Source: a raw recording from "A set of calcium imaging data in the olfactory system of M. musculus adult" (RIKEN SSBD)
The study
In vivo two-photon GCaMP imaging (Olympus FV1000) of the adult mouse olfactory system, from sensory neurons to mitral/tufted cells. It compares activity during nasal airflow (natural breathing, artificial sniffing or continuous flow) and during odors at several dilutions.

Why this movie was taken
It is one of a series pairing benzaldehyde or valeraldehyde with periodic or continuous airflow; another file has the same caption. Here: olfactory bulb mitral/tufted cells (dendrites in glomeruli, inferred), benzaldehyde 1:100, one artificial sniff per 0.6 s (odor and airflow inferred from labels, timing also from the series' signals). GCaMP variant and odor times are unknown. Both panels show the same 509 x 24 µm strip, 0.66 µm per pixel. Top: fluorescence in gray, lightly smoothed. Bottom: dF/F against the mean of 39-44 s, 4 µm blur: black no change, red +30%, yellow +80%, white +150% or more, blue -25%, cyan -50%. 395 frames, 0.106 s apart, each the mean of 3 scans, cover 39.0-80.8 s of an 81 s recording. Motion and bleaching are not corrected; detector offset is not subtracted.

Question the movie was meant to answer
Does fluorescence along the strip change during periodic airflow and odor, and if so where, when and in which direction?

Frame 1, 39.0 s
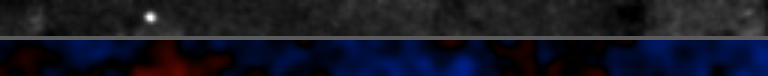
Mitral and tufted cells, the output neurons of the mouse olfactory bulb, are probably being imaged here where their apical dendrites branch inside glomeruli. Each glomerulus receives axons from sensory neurons expressing one odorant receptor. Those axons release glutamate onto the dendrites, depolarization lets calcium in, and GCaMP brightens. Periglomerular and granule cells inhibit the same neurons, so calcium can also fall below rest. In other work, airflow alone can drive some sensory neurons mechanically, locking bulb activity to the sniff. The experiment asks how benzaldehyde adds to or reshapes that rhythm when air is drawn every 0.6 s, about six frames per cycle. At 509 µm, the strip probably crosses several glomeruli.

No strong response is under way. GCaMP fluorescence is dim and diffuse, as expected of interwoven neuropil, with darker gaps that may be vessels or borders between glomeruli. One compact bright spot could be a small cell body, a process seen end-on or an autofluorescent particle. Most of the strip lies slightly below its 39-44 s mean, while a patch tens of micrometres wide near the spot lies modestly above it. Different glomeruli may be at different sniff phases, but a single frame cannot separate that from noise or tissue movement.

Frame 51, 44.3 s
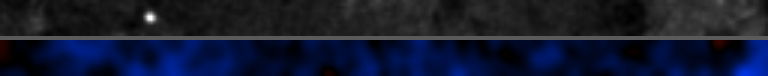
The mitral and tufted cell dendrites are being driven up and down by every artificial sniff, with no odor response yet. Calcium swings at 0.60 s intervals in every main territory, about nine cycles so far, rising slightly at moments such as 39.8, 41.7 and 43.5 s and dipping below its mean now. Companion recordings with continuous airflow lack this swing, so pulsed air drives it, probably through mechanically sensitive or odor-tuned sensory neurons.

The swing is uneven. It reaches roughly 10-12% either side of the mean at the far end beyond the dark gap and around the compact spot, about 6% in several other stretches, and only 3% in the neuropil beside the gap, as if separate glomeruli receive different airflow drive. The strongest single rise, at 39.8 s, is about +15-20% beyond the gap. The compact spot stays in place to well under 1 µm, which argues against sideways movement; it saturates the display, so its own calcium cannot be judged.

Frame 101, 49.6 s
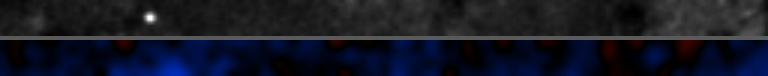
The mitral and tufted cell dendrites keep following each sniff with little change in strength. Calcium is above its mean along much of the strip at 45.2, 47.0 and 48.8 s and below it at 46.1, 47.8 and now, all points on one unbroken 0.60 s rhythm. The swing stays largest at the far end beyond the dark gap and around the compact spot, and smallest beside the gap, as in the first five seconds. That constancy shows stable airflow drive, with no sign of adaptation or an odor response.

One site roughly 20 µm across, between the spot and the gap, adds something of its own. It rises by about 20-30% near 48.2, 48.8 and 49.3-49.4 s and is back near baseline by 49.6 s. Three rises about one sniff apart suggest that one or a few tufted or juxtaglomerular cells briefly responded more strongly to successive sniffs, with the strip's edge cutting the structure. A sustained benzaldehyde response is not evident.

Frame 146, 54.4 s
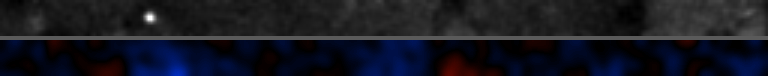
The mitral and tufted cell dendrites remain sniff-locked, and the territory around the compact spot responds earlier than its neighbours in each cycle. This neuropil, roughly 45 µm wide, is already up about 10% at 50.5 s while much of the strip is below its mean. Nearly everything is raised at 51.2 s, and by 51.9 s this patch has fallen while the far end is still high. At 52.8 s it again rises first.

Across the cycle it leads most of the strip by about 0.1 s and the neuropil beyond the gap by about 0.15 s. This is probably a glomerulus with faster sensory drive or earlier inhibition. One shared tissue movement would not produce such stable, territory-specific phases.

The small site between the spot and the gap is up at 51.2, 53.6 and 54.4 s but low at 51.9 s, so it too follows the sniffs, irregularly. No lasting benzaldehyde response is evident.

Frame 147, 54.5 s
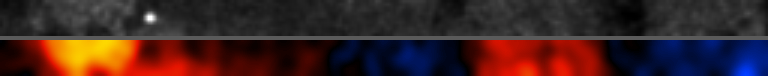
Mitral and tufted cell dendrites in at least two separate territories have abruptly switched on, probably at the first sniff carrying benzaldehyde into the nose. Within one frame, about 0.1 s, a patch roughly 55 µm wide, beside the compact spot on the side away from the dark gap, jumps from near baseline to about +60-70%. A second, about 80 µm wide and ending near the gap, reaches some +20-25%. These sizes fit single glomeruli, whose sensory axons would release glutamate nearly synchronously onto many dendrites.

Neuropil around the spot rises by about 20%, whereas the stretch before the second territory and the far end beyond the gap stay slightly below their means. That patchwork argues for receptor-specific drive rather than the shared airflow rhythm. The strongest rise also exceeds earlier sniff swings there about tenfold, and the unshifted spot makes sideways movement an unlikely cause. Because a companion benzaldehyde recording under continuous airflow begins with the same two territories, an unusually strong air pulse is a poor explanation.

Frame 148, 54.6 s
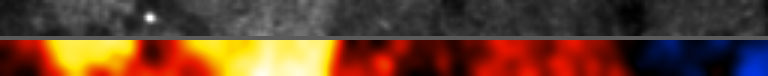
Mitral and tufted dendrites in a third, larger territory have now joined, about 0.1 s behind the first, so the probable benzaldehyde response is recruiting glomeruli in sequence within one sniff. Neuropil about 85-100 µm wide, between the compact spot and mid-strip, leaps from near baseline to roughly +70-120% in one frame, and its raw fluorescence brightens clearly. Its abrupt mid-strip border suggests the edge of one glomerulus, though two neighbours could be merged.

The first patch climbs further, to about +75-85%, while the territory beside the gap holds near +20-25%, so both made most of their rise earlier. The same order appears in a repeat and under continuous airflow, so it is unlikely to be chance. In other work, glomeruli activated by one odorant receive glutamate at different onset latencies, spread over some 0.25 s (PMC8059884), which could explain this late but larger response. The stretch before the gap territory is now weakly raised, whereas the far end stays below its mean, through either inhibition or sniff phase.

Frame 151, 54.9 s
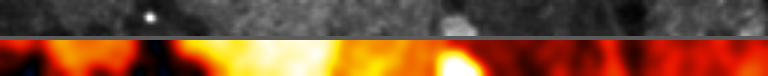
The mitral and tufted dendrites are now peaking in turn, glomerulus by glomerulus, within what is probably a single odor-laden sniff. The large third territory reaches +150% or more at 54.7 s and begins to ease by 54.9 s, while the first patch has already fallen from about +75% to +45%, as sensory drive wanes or inhibition curtails firing.

Two later sites are still rising. A sharply bounded one, about 20 µm wide and cut by the strip's edge, goes from near baseline at 54.6 s to about +140% or more. It is the site that rose briefly with sniffs before the odor, and it lies in the dark seam between two territories, where juxtaglomerular cell bodies would sit. The neuropil between it and the third territory, only weakly raised until 54.7 s, reaches +50-70%. Such staggering fits glomerulus-specific latencies more than one shared airflow pulse.

The far end rises from below its mean to about +25-35%, well beyond its usual sniff swing, so it too is probably driven by odor. Neuropil beside the spot is returning toward baseline.

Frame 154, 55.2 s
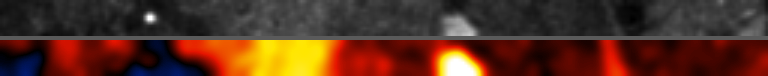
Most mitral and tufted dendrites are clearing calcium as the first strong sniff response wanes, while the large third territory already answers the next sniff. It falls from about +150% to +50% by 55.1 s, then rebounds to roughly +80% at 55.2 s, about 0.6 s after its first rise, which supports odor-driven input repeating with each sniff. The first patch, which led before, keeps sinking to about +15%, perhaps through inhibition or weaker drive.

The sharply bounded site stays above about +135% while neighbouring neuropil drops to about +20%. Its crisp outline and position in a seam favour cell bodies over neuropil. Yet at some 22 µm across it is wider than typical glomerular-layer somata, about 6-10 µm (PMC6096045), so this juxtaglomerular site may hold several tufted cell bodies or be the corner of a small glomerulus. A narrow band beside the dark gap also holds near +30%, probably a single process, visible as a thin line. Neuropil around the spot is back at its mean.

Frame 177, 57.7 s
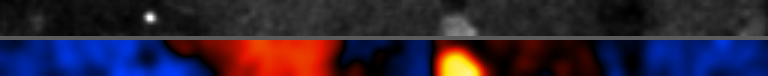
Mitral and tufted dendrites in the large third territory fire once per odor-laden sniff, each response weaker than the last. Calcium peaks near 55.4, 56.1, 56.7 and 57.2-57.3 s at about +135%, +115%, +110% and +90%, falling to +30-50% in between, so sensory neurons or their synapses are probably adapting. The juxtaglomerular site rides these pulses more smoothly, easing from about +140% to +90%.

The early-responding first patch does the opposite. It crosses its mean at about 55.5 s, reaches -15% by 56.9 s and loses its sniff rhythm almost completely, although airflow continues. Lateral inhibition is one explanation. In other work, however, calcium suppression in these cells nearly always came with reduced glutamate input (PMC8059884), so silenced sensory drive is at least as likely.

Elsewhere calcium sinks but keeps pulsing: around the spot, the far end and the band next to the third territory still follow each sniff by a few percent. Strong excitation has therefore narrowed to one glomerulus and the juxtaglomerular site, while weaker sniff input persists in many.

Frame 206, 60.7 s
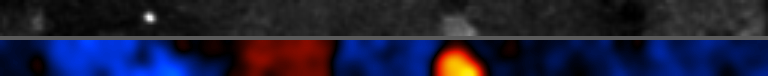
Mitral and tufted dendrites in the large third territory keep pulsing with the odor-laden sniffs, but the drive is weakening. Calcium peaks near 57.9, 58.4, 59.1, 59.7 and 60.2 s at about +80%, +65%, +55%, +65% and +50%, making ten responses since 54.7 s. It then sinks to about +10% by 60.7 s, lower than between any earlier pulses, which may mark the end of the odor. The juxtaglomerular site also drops steeply, from about +105% at 60.3 s to +60-65%, after pulsing with each sniff.

The first patch settles about 20% below its mean with almost no rhythm, strengthening the case for sustained suppression or silenced input. Neuropil around the spot falls from about -5% to -15% but follows the sniffs until the last odor pulse, so its inputs were weakened rather than cut off. The far end also pulses weakly while its mean sinks toward -10 to -15%. Neuropil between the juxtaglomerular site and the gap slips from weakly raised to baseline.

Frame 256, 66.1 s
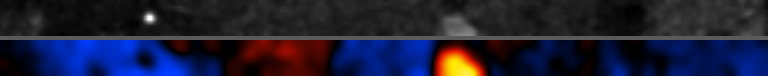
The mitral and tufted dendrites of the large third territory have stopped their strong pulses, so odor delivery has probably ended after about six seconds. Only a low, irregular plateau of about +5-25% remains, with a residual sniff swing like that before odor. Companion recordings with either odor and either airflow pattern also lose this territory's strong pulses near 60.5 s, which favours odor offset over adaptation.

The juxtaglomerular site stays near +55%, fluctuating between about +40% and +80% without a clear sniff rhythm. This is too lasting for calcium clearance alone, so its cells probably keep firing.

Beyond the dark gap, the far end follows every sniff, and its mean climbs from about -10% back toward baseline, as if recovering from odor-evoked inhibition or adaptation.

The first patch, the spot's surroundings and the band between the third territory and the juxtaglomerular site sit about 20%, 14% and 12% below their means and have virtually lost their sniff rhythm, although airflow still drives the far end. Silenced input or maintained inhibition fits this better than progressive bleaching.

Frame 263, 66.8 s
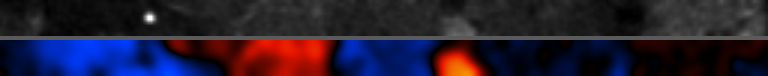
The mitral and tufted cells keep the state that followed the odor, with no new strong response. The third territory edges up from about +15% to +25% in its core between 66.6 and 66.7 s. Rises of this size recur irregularly there since 61 s, so this is weak ongoing activity and residual airflow drive rather than returning odor.

The far-end neuropil completes a full swing: below its mean at 66.1 s, slightly above at 66.3-66.4 s, below at 66.6 s and at or above its mean again now. It shows that artificial sniffs still reach the nose and still excite this glomerulus.

The juxtaglomerular site falls from about +70% to +45%, within the range it has wandered over since 61 s. Its drop while the third territory edges up argues against one shared focus shift. The first patch and the spot's surroundings remain low and without rhythm, and the gap-side territory is still quiet.

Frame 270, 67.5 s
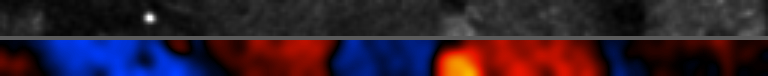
Mitral and tufted dendrites in the territory between the juxtaglomerular site and the dark gap have begun to burst, probably once per sniff. Across about 80 µm, calcium jumps from near baseline to about +20% at 67.0 s, falls back by 67.3-67.4 s, and jumps again to about +20% at 67.5 s. Two sharp rises 0.5-0.6 s apart fit the sniff cycle, and they already far exceed this territory's pre-odor swing of about 3%. It had been at or below baseline and almost without rhythm since about 61 s, so it may be escaping inhibition, recovering from adaptation, or rebounding after the odor.

The juxtaglomerular site moves between about +45% and +65%, no more than before, so it need not share this input. The third territory eases slightly, and the first patch and the spot's surroundings stay low. Such selectivity argues against strip-wide motion. The far end keeps its weak swing, dipping at 67.2 s.

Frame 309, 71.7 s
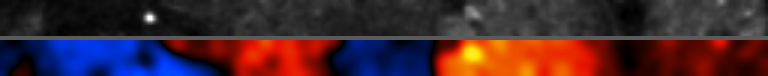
Mitral and tufted dendrites in the gap-side territory fire a growing burst with every sniff, so activity has moved to this glomerulus. Calcium peaks near 67.6, 68.2, 68.8, 69.4, 70.0, 70.6 and 71.3 s at about +40%, +65%, +95%, +125%, +130%, +140% and +135%, returning to about +5-40% in between, and rises again now. Growth over six sniffs, then a plateau, suggests facilitating input or waning inhibition.

The bursts fall nearly half a cycle later in the sniff than this territory's pre-odor swings, whereas the far end keeps its usual timing. The circuit has therefore changed when it fires, not just how strongly. A companion benzaldehyde recording repeats both features, but one with continuous airflow has no such train, so the bursts need pulsed air. That makes a second odor delivery unlikely; a rebound after odor is a plausible guess.

A small structure beside the juxtaglomerular site pulses with the dendrites to above +130%, probably a separate cell or process, while the site itself holds near +50-60%. The first patch, the spot's surroundings and the band toward mid-strip stay low.

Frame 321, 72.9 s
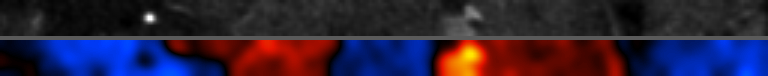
Mitral and tufted dendrites in the gap-side territory fire two more large bursts one sniff apart, then lose that drive. Calcium leaps from about +45% to +130% at 71.8-71.9 s, falls to +30% at 72.2 s, and reaches about +135% at 72.4 s, the tenth burst in the train. By 72.9 s it is only about +15%, well below its level at 71.7 and 72.3 s, which should share that sniff phase. Odor can hardly explain this, since its responses ended long before; airflow may be stopping, inhibition growing, or one sniff arriving late.

The far end peaks at 71.7 and 72.3 s, just before each burst, and dips about 0.1 s after it. It therefore leads by roughly a quarter of a cycle rather than swinging in opposition. It then sinks to about -15% without its expected recovery, so both territories probably lose excitation.

The small structure beside the juxtaglomerular site pulses with the dendrites, between about +70% and +145%; the site holds near +50%. The third territory stays near +15-25%, and the low territories hardly change.

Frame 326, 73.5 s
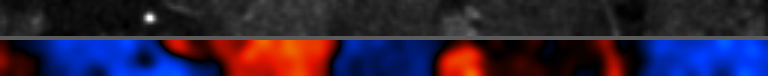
Mitral and tufted dendrites in the gap-side territory have now missed a whole sniff, so their phasic drive has probably stopped. After the 72.4 s burst the next was due near 73.0 s, but calcium only decays, from about +15% to near baseline by 73.4-73.5 s. The far end also shows no swing and sinks from about -15% to -20%. Losing both rhythms together favours an end of the artificial airflow. Companion recordings under continuous airflow, which have no sniff rhythm to lose, show the same far-end fall at this time. Ongoing flow itself probably gave this glomerulus tonic drive.

The small structure beside the juxtaglomerular site fades from about +70% to +35%, and the site eases from about +50% to +35%, as expected without new input.

The third territory instead climbs from about +20% to +35% in its core, without a sniff-like jump. Release from lateral inhibition or spontaneous firing could explain this; lingering odor is less likely, since the strong odor pulses ended about 12 s earlier. Its unchanged suppressed neighbours argue against a strip-wide focus shift.

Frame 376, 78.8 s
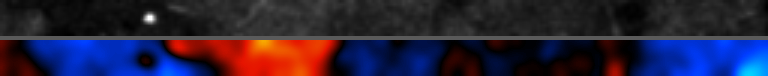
Mitral and tufted dendrites in the gap-side territory and the far end stay without sniff-locked bursts, as expected if the artificial airflow has stopped. No 0.6 s rhythm above about 1% remains anywhere in the strip. Gap-side calcium settles a few percent below its mean, and the far end holds near -20%, its outer edge drifting toward -35%. Because the reference mean was taken during airflow, this low level may be lost sensory drive rather than active inhibition.

The juxtaglomerular site fades from about +35% to +5% over five seconds, too slowly for calcium clearance alone, so its firing is probably winding down.

The third territory is the only large stretch left clearly active. Its core averages about +35% but waxes and wanes between about +20% and +50%, each irregular wave lasting roughly 0.7-1.3 s. Spontaneous bursting is a plausible source, and the animal's own breathing another; slow focus drift would not fluctuate so fast. The spot's surroundings recover slowly from about -11% to -7%, while the first patch stays flat near -18%.

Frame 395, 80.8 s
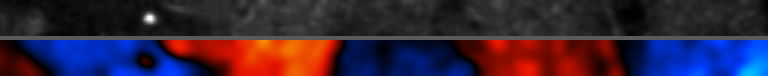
Mitral and tufted dendrites in the gap-side territory are becoming active again, but without their earlier sniff-sized bursts. Their calcium stays at the mean until 79.5 s, steps up to about +15% by 79.8 s, and is still near +18% across some 80 µm at 80.8 s. The rise outlasts one 0.6 s cycle and shows only small fluctuations, so weak tonic drive or relief from inhibition fits better than restored phasic input. A repeat recording shows the same late step at about 80.3 s, which makes local tissue drift an unlikely cause.

The juxtaglomerular site does not join this rise and slips slightly below baseline, so its own firing has probably stopped.

The third territory keeps its irregular waves, mostly +25-50%, while the first patch stays near -18% and the far end near -20%, neither with a clear rhythm. The spot's surroundings have recovered to about -4%, so suppression there is lifting while the first patch remains silenced.

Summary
Mitral and tufted cells collect sensory neuron input through dendrites in glomeruli, while local interneurons restrain them, so calcium can rise or fall. From 39 to 54 s these dendrites swung with every artificial sniff, at 0.60 s intervals and by 3-12% either side of the mean. At 54.5 s, probably as benzaldehyde arrived, a patch beside the compact spot jumped to about +60-70%. A larger third territory followed 0.1 s later, reached +150% at 54.7 s and fired ten weakening pulses, one per sniff, until 60.2 s. A juxtaglomerular site, perhaps a group of tufted somata, reached about +140% and stayed near +55% long after. The first patch fell below its mean by 55.6 s, lost its rhythm and never recovered. From 67.0 to 72.4 s the gap-side territory fired ten sniff-spaced bursts that grew to about +140%. At about 72.6 s all sniff rhythm stopped. The third territory then rose to an irregular +20-50%, and gap-side calcium stepped up weakly at 79.6-79.8 s.

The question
Yes: fluorescence changes with periodic airflow and probably with odor, differently in each territory. Sniff-locked swings fill the strip before 54.4 s and are absent in companion recordings with continuous airflow. Increases begin at 54.5-54.9 s in the first patch, third territory, gap-side neuropil, juxtaglomerular site and far end. Lasting decreases follow in the first patch from about 55.6 s and, more gradually, around the spot and in the band next to the third territory (60.7 s shows both signs). A second rise comes at 67.0-72.4 s, in the gap-side territory (71.7 s). Opposite states persist at 80.8 s. Odor and airflow times are not recorded. Companion recordings with either odor share the onset near 54.5-55 s and lose strong third-territory pulses near 60.5 s; all lose far-end fluorescence near 72.8 s. An odor of about six seconds and a later airflow stop are therefore likely but inferred. The spot's stillness argues against sideways shifts; slow focus drift and bleaching could bias small, late changes.

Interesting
1. The first patch responded first at 54.5 s, then sat nearly 20% below its mean without rhythm for 25 s while sniffs still drove the far end. Lateral inhibition is possible, but elsewhere such suppression nearly always came with reduced glutamate input (PMC8059884), so its sensory neurons may be silenced. The sequence is clear, the mechanism uncertain. Image glutamate and calcium together in this glomerulus, then block GABA receptors.

2. The gap-side bursts began about 6.5 s after the last odor pulse and fell nearly half a sniff cycle later than this territory's pre-odor swings. A repeat recording did the same; continuous airflow gave no such train. A rebound that needs pulsed air is plausible, and a second odor delivery unlikely. Responses to odor offset are rare, in about 2% of glomerular regions in one survey (PMC3578271). The bursts and their shift are certain, the cause a guess. Vary odor duration and sniff rate.

3. After the rhythm stopped near 72.6 s, the third territory became more active, with irregular waves of roughly 0.7-1.3 s. Loss of inhibition or the animal's own breathing could drive them; confidence is low. Stop airflow deliberately while recording respiration, alongside a calcium-insensitive marker.

